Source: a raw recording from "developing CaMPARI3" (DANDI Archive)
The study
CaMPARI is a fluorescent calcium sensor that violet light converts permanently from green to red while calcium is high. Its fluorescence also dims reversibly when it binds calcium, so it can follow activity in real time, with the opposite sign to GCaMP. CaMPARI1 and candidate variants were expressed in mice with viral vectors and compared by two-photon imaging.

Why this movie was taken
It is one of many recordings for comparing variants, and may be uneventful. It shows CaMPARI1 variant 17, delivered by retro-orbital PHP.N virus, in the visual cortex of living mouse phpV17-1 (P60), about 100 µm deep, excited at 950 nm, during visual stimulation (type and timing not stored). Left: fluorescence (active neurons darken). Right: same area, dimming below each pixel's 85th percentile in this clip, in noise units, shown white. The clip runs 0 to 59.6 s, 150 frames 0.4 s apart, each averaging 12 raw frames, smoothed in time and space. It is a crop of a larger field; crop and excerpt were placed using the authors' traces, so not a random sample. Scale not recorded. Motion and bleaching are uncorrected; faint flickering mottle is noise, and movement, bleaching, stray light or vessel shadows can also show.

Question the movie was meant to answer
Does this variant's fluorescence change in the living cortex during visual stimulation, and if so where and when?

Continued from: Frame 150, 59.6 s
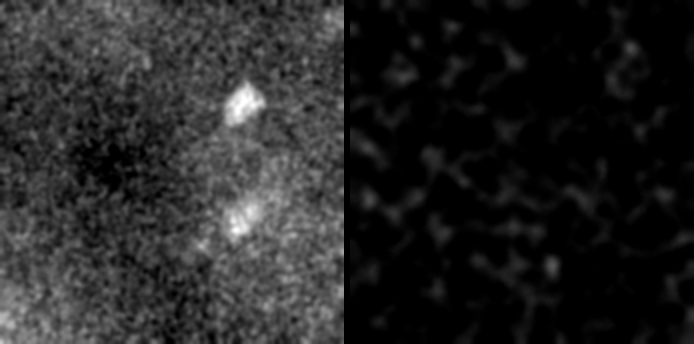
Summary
Variant 17 turns calcium entry into dimming: spikes open calcium channels, calcium binds the sensor's sensing part, and its fluorescence falls until pumps and exchangers restore low calcium. In this movie, the brighter of two probable neuronal somata dimmed strongly and recovered five times, losing 28 to 47 per cent of its light above the neuropil. It stayed bright until about 6 s, then dimmed briefly, peaking near 7 s and mostly recovering by 8.8 s. A second response began at 9.6 to 10.4 s, peaked near 11 s and cleared by about 14 s. After a weak step down at 16 s, the third began at 18.4 s, held until about 21.6 s and was still not fully cleared at 25 s. The fourth peaked at 26.4 s and, with a small rebound near 30 s, left residual dimming until the fifth began by 32.0 s. The fifth peaked at 33.6 s and cleared by about 38 s. The cell then showed only weak dips of 12 to 16 per cent, near 40, 44, 48, 51 and 57 s. The second soma never showed convincing cell-shaped dimming. A faint body cut off by the field's edge dimmed alongside the first neuron, most clearly at 19 to 22 s.

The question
The movie answers this partly. Variant 17's fluorescence very probably does change in living cortex, in one bright soma, at about 7, 11, 18 to 24, 26 to 28 and 32 to 36 s, and probably in the faint body at the field's edge. The bright soma returned close to its starting brightness, so bleaching or permanent conversion is unlikely. Sideways movement was too small to cause the losses, and the soma faded without blurring. A shift in depth is harder to exclude, because the field darkens slightly at the same times; but the second neuron stayed bright, and the first neuron and the edge body dimmed in changing proportions. In other work, CaMPARI dimmed in some visual cortex neurons during drifting gratings [PMC9871923]. Here calcium was not measured independently, and without stimulus times the movie cannot show that vision drove these events.

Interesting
1. The first neuron responded strongly five times by 36 s, then only weakly for over 20 s. The stimulus, brain state or spontaneous firing may have changed. I am fairly sure of the drop, unsure of its cause and of whether the weak dips are spikes or small shifts. Repeated trials with logged stimuli, pupil size and running would help separate these.

2. Dimming halved in about 1.1 s after the first response but in about 2 s after the third and fourth. Longer firing could load more calcium, but the fourth had a brief crest, so late spikes or an incompletely cleared load may matter too. Purified CaMPARI1 releases calcium at 0.29 per second [PMC6202339], a half-time near 2.4 s, so this variant in a warm brain is at least not slower. I am moderately sure of the difference. Cell-attached recording during imaging, without time smoothing, would relate spike number to duration.

3. The second soma stayed bright while the more distant edge body dimmed with the first neuron. Cells sharing input or stimulus preference could do this, as could uneven movement in depth. I am fairly sure the edge body dimmed, less sure that it is a neuron. Imaging the wider field at several depths, with a calcium-insensitive second colour, would test this.

